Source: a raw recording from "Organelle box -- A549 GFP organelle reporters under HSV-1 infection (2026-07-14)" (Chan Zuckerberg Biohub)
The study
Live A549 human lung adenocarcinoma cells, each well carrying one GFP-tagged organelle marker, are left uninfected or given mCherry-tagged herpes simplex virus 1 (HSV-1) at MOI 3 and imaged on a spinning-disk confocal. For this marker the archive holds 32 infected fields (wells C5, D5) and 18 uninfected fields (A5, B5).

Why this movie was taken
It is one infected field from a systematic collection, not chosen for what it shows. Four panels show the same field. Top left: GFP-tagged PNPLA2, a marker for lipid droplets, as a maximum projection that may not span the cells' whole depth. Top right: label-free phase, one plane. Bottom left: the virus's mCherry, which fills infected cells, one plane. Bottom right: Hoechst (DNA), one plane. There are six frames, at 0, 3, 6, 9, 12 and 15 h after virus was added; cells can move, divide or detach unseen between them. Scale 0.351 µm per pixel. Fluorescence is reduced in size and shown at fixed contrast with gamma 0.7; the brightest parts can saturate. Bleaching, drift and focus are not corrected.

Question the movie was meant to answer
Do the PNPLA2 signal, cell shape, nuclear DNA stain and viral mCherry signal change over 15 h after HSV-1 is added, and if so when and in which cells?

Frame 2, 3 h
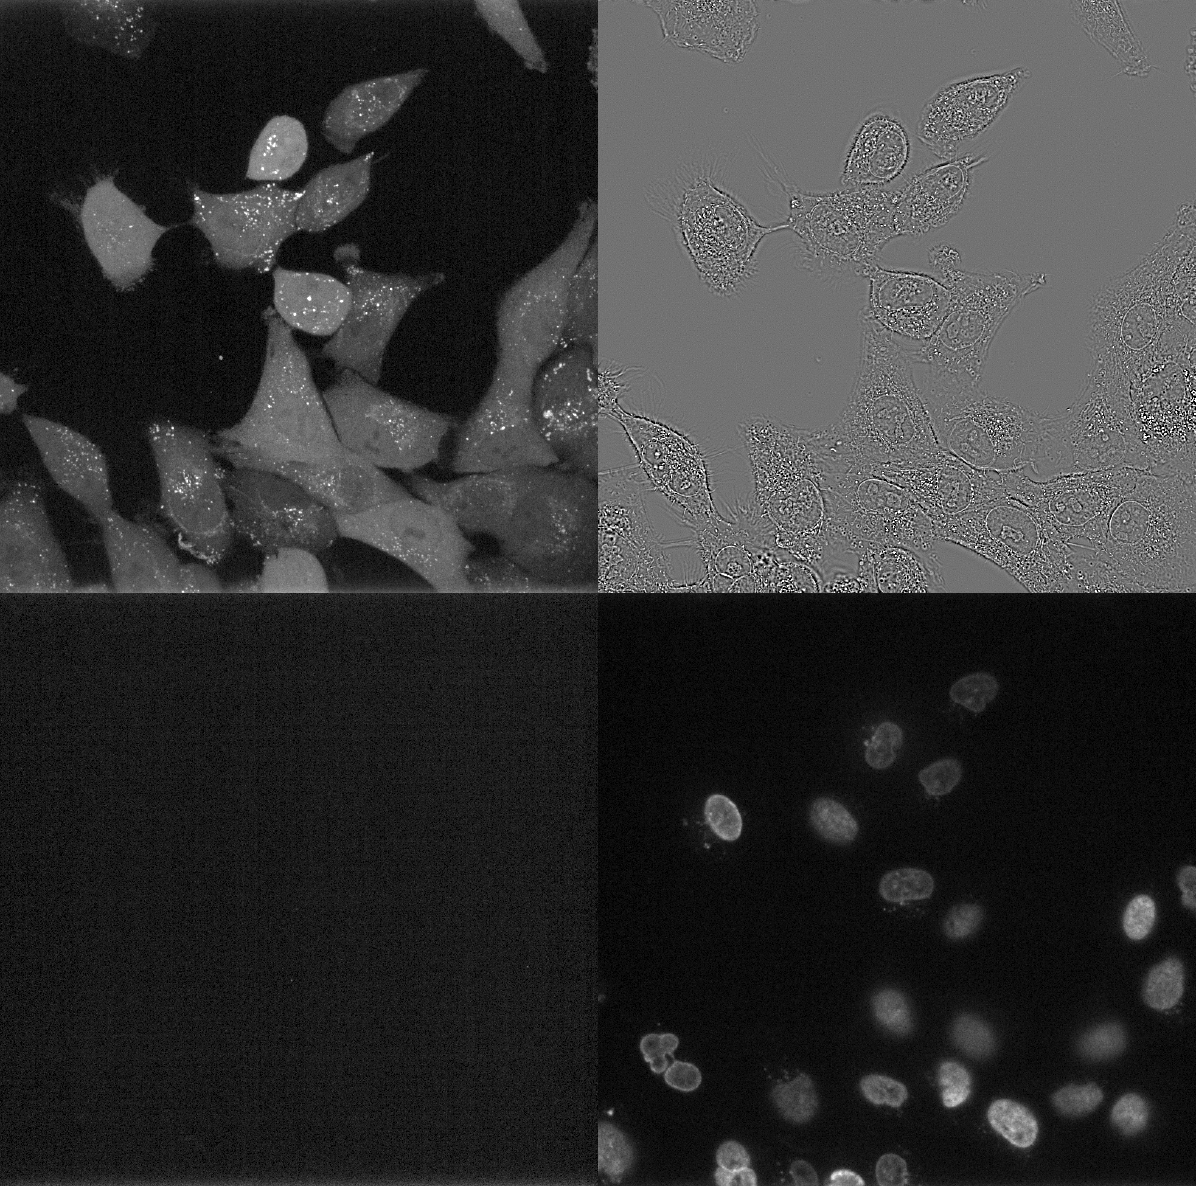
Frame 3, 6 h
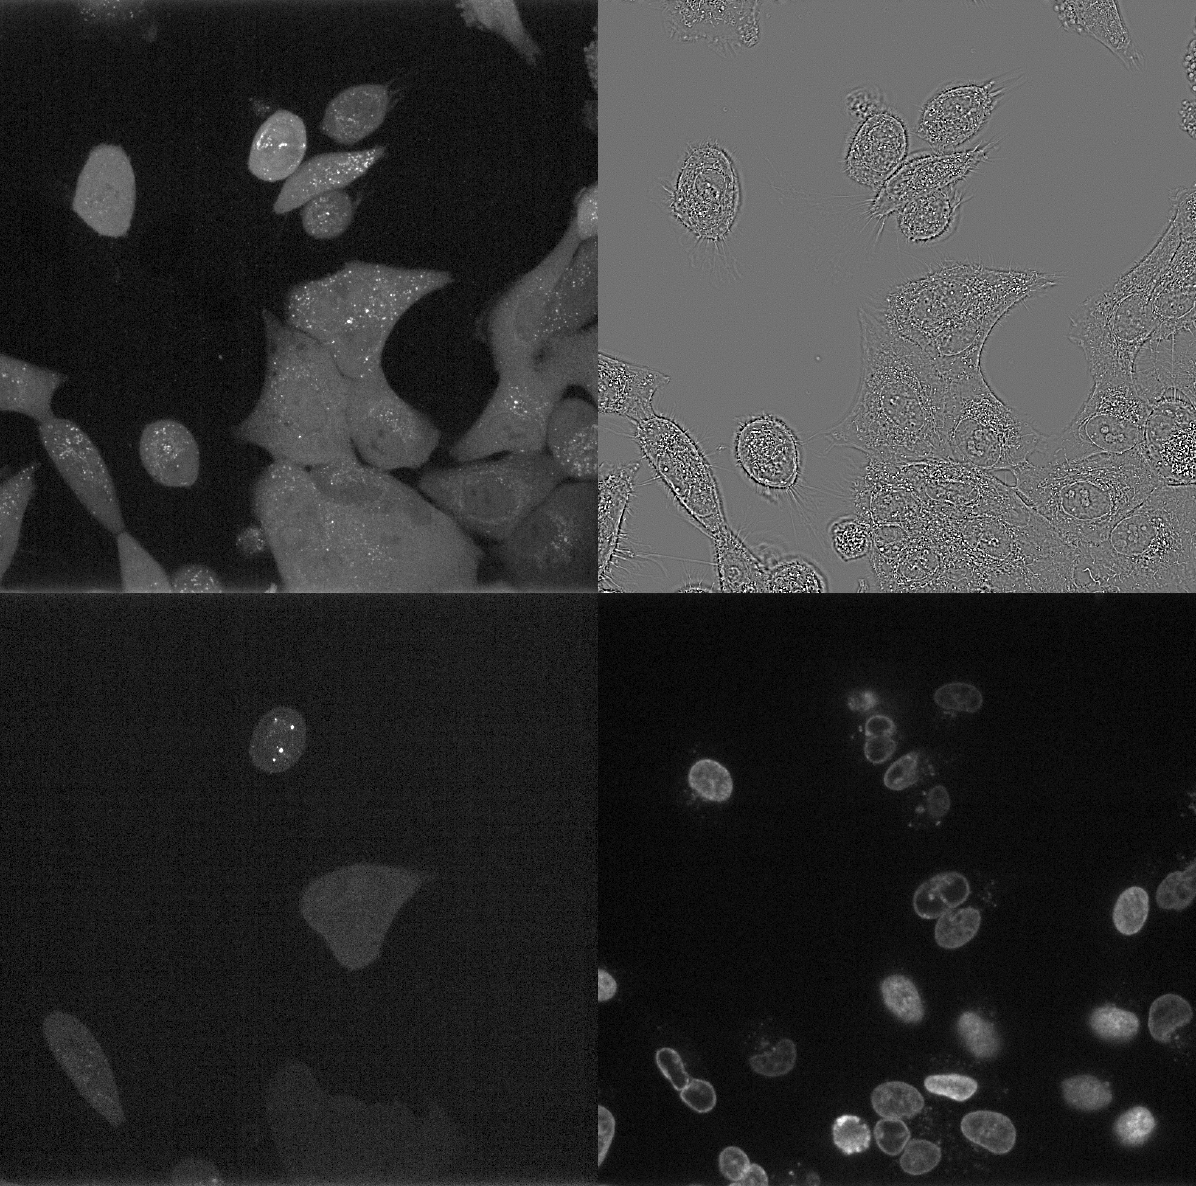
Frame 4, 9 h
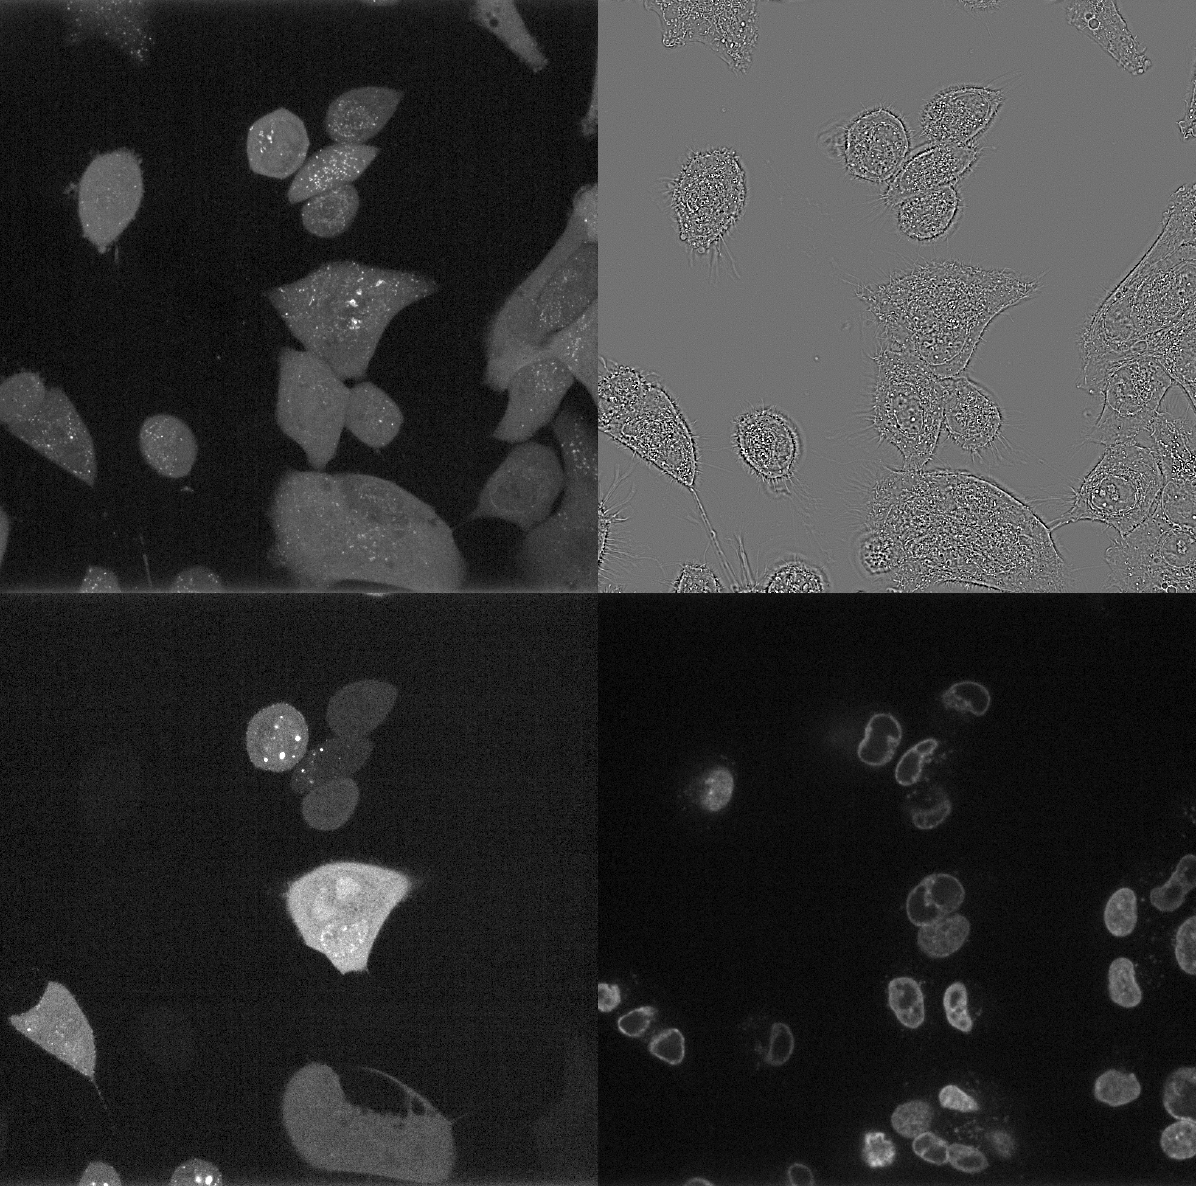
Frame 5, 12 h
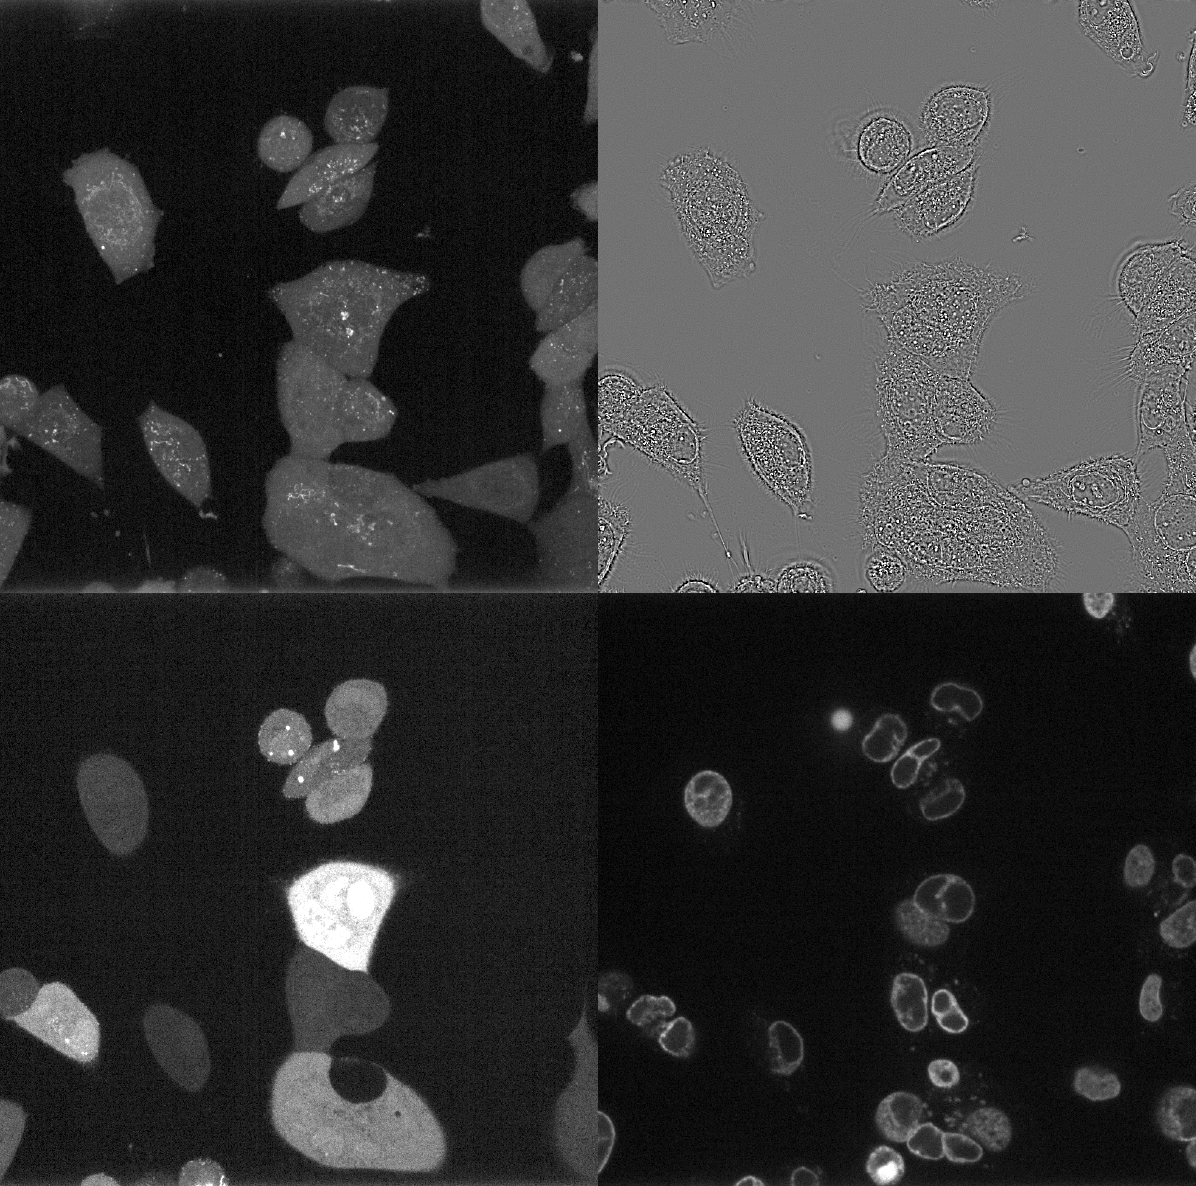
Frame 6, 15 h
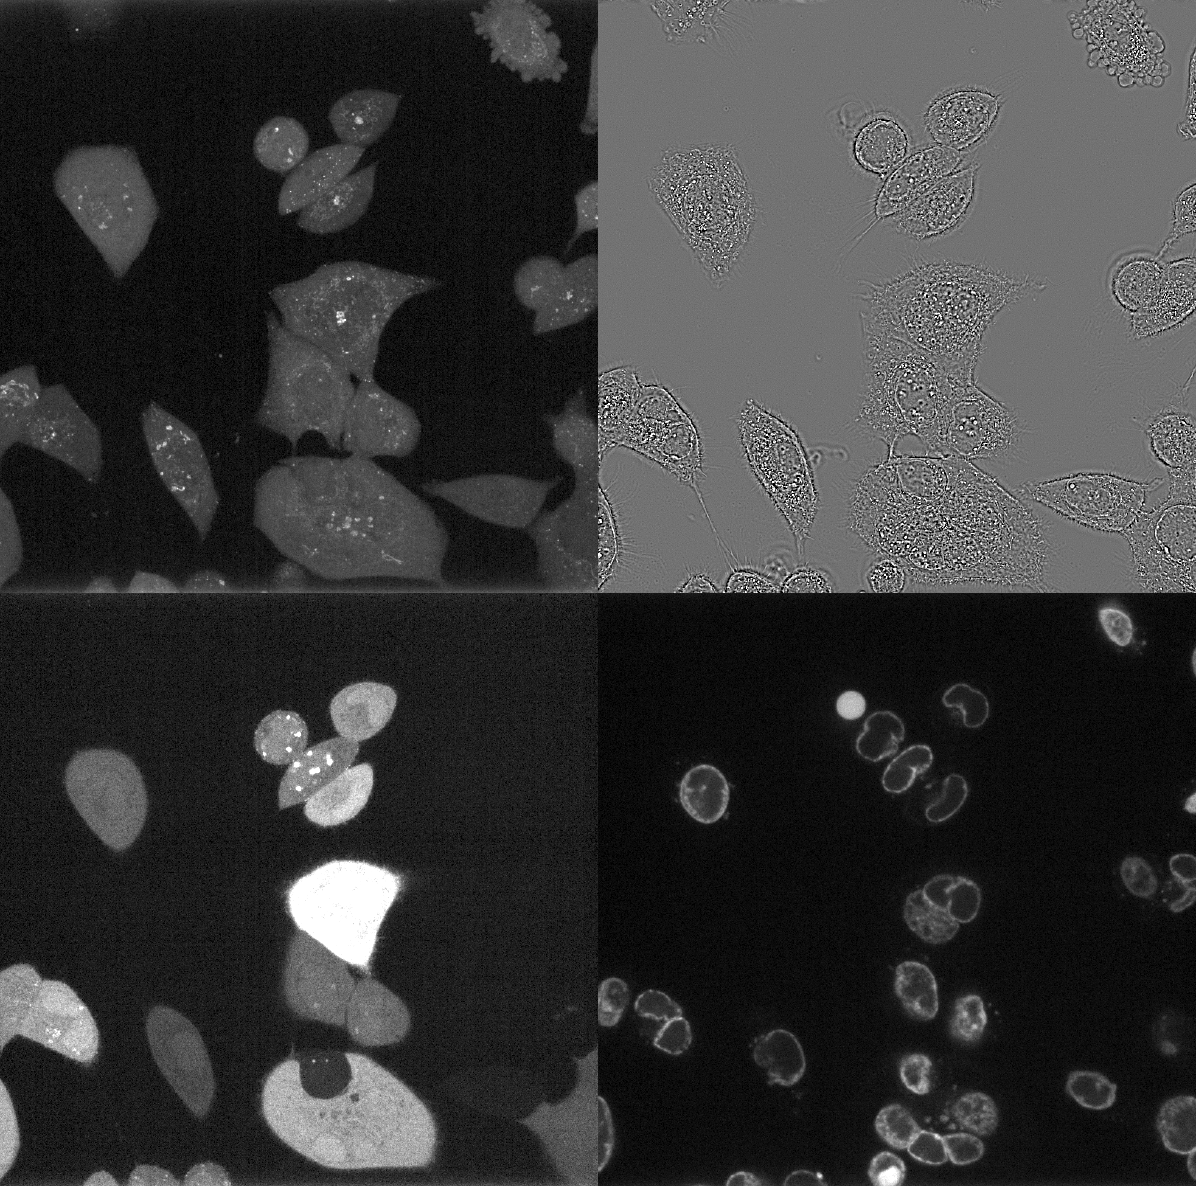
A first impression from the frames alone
Two nuclei in one infected cytoplasm stay at different stages for at least 6 h. Seen: from 9 h the upper nucleus has a Hoechst rim and smooth mCherry-bright patches where DNA stain is excluded. The lower nucleus keeps filled chromatin to 15 h, although the shared cytoplasm becomes almost saturated with mCherry. The large mass also holds both nuclear types. Known: HSV-1 replication compartments grow from individual genomes inside a nucleus, while viral proteins made in the cytoplasm can be imported by any nucleus. Inference: viral proteins in the cytoplasm are not enough to convert a nucleus, so nuclear state may depend on how many genomes entered it, or the second nucleus may be silencing or resisting the virus. The pair acts as an internal control for cytoplasmic state.

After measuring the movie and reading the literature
Nuclei in a virus-fused cell stay unequal
In one field of herpes-infected cells, two of two fused cells each kept a nucleus with its DNA evenly spread beside nuclei hollowed out by infection up to 15 h, but in two cells from other fields every nucleus became at least partly hollow, and why they differ was not tested.

What the claim most needs could not be run: a DNA z-stack, a genome label and a membrane marker. Hoechst is a single plane, so a hollow nucleus cut through its cap could look filled. The outline of the lower nucleus argues against this at 6 h, when it is as sharp as its partner's, and its section does not shrink; at 12 h it is softer.

Two neighbouring cells are separate at 3 h, one bright and one dim in GFP. By 6 h the border is gone, and GFP and viral mCherry are similar throughout. They fused. The first reader did not report this, and it matters: the nuclei come from different cells with different infection histories, so the pair is not a pure control for cytoplasmic state.

From that first frame the upper nucleus is hollow, its chromatin pushed aside, and at 9 h its spaces are rich in mCherry. The lower is filled in 4 of 4 frames, 6 to 15 h. Its centre-to-rim DNA ratio (0.79-0.86) lies in the uninfected range; the upper's (0.28-0.45) is below all 117 uninfected nucleus-frames. The large fused mass similarly ends with three hollow nuclei and one still filled, with a softer outline.

Is the lower nucleus late, uninfected or resisting? I cannot tell. At 9 h it holds mCherry foci, 7 or 4 depending on settings, but they do not lie in DNA-poor places (P = 0.25), and foci outside nuclei occur in other cells. Small holes at 15 h are matched in 7-14% of uninfected nuclei. I had first taken both as signs of catching up; the controls do not support that. Silencing stays open.

The count limits the claim. Of four assessable multinucleate cells, two, both in this field, keep a filled nucleus to 15 h. In the other two, from other fields, all nuclei became wholly or partly hollow by 12-15 h; one of these shows no measured difference at 9 h. A third infected field had no fused cell that I found.

GFP is a projection, but single-plane mCherry also shows one continuous cytoplasm. Display saturation hides late mCherry, not DNA. Frames 3 h apart hide the exact time of fusion.

No paper accompanies the data. The nearest that I opened shows HSV-1 onset varying by more than 3 h between separate cells; others show that few genomes start replication per cell, and that compartments mostly start from single genomes. What remains new is a lasting difference between nuclei of one fused cell. I judge it a modest new case of a known kind; genome arrival and number is the likeliest cause, but is inferred only.

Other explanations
(a) Single-plane artefact: the lower nucleus is hollow but cut through its cap. FOR: one plane, late overlap, edge softer at 12 h. AGAINST: sharp full outline at 6 h (0.241, the same as the upper nucleus at 0.215), section not shrinking (1,558, 1,769, 1,823 px at 6, 9, 12 h), filled in 4 of 4 frames. About 13%. For D in the mass, whose edge is soft (0.130 at 12 and 15 h), the risk is higher, about 25%. (b) No common cytoplasm, only overlap: GFP is a maximum projection, but single-plane mCherry is also continuous. About 3%. (c) Silencing or resistance in the lower nucleus, with genomes present. Nothing measured excludes it: the foci are unidentified and the holes ordinary. About 20%. (d) No genome entered the lower nucleus, possibly with later entry blocked. Not separable; a version of the best explanation. (e) Different cell-cycle state or ploidy of the parents: not tested, about 10%. (f) Bleaching or drift would affect both adjacent nuclei; saturation affects late mCherry, not Hoechst.

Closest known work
NEAREST: PMC5671993 (opened by keyword): onset of HSV-1 mCherry expression differs by more than 3 h between separate cells. Same: asynchrony of infection in live cells. Different: between cells, not between nuclei sharing a cytoplasm; that is what is left as new. PMC5161387 (opened by keyword): expression correlates with number of genomes initiating replication per cell. PMC6546242 (opened by keyword): compartments mostly start from single genomes. PMC2991270 (opened by keyword): compartments grow and push host chromatin to the rim, as in the upper nucleus. PMC9431706 (opened by keyword): superinfection exclusion mentioned. PMC13556964 (opened by keyword): HSV-1 fusion of infected with uninfected cells is known; nuclear stage not treated in the passages read. PMC5378911 (abstract only): chromatin marginalisation. Ten searches gave no report of lasting nuclear asynchrony in a fused HSV-1 cell; only passages were read, and older subscription literature is not covered.

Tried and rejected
My first version read the 15 h holes as the lower nucleus starting to convert: withdrawn, because uninfected nuclei have similar holes. It read the 9 h foci as early compartments: withdrawn to unidentified, because they are not DNA-poor (P = 0.25) and the count falls from 7 to 4 with different settings. It called the other2 nuclei out of step: the measurement does not show it. Peripheral placement of foci not significant. Automatic segmentation and watershed areas merge nuclei and read blur as filled, so no rate of filled but bright nuclei is claimed. Binucleation by failed division is rejected for the central cell because both parents are visible at 3 h.

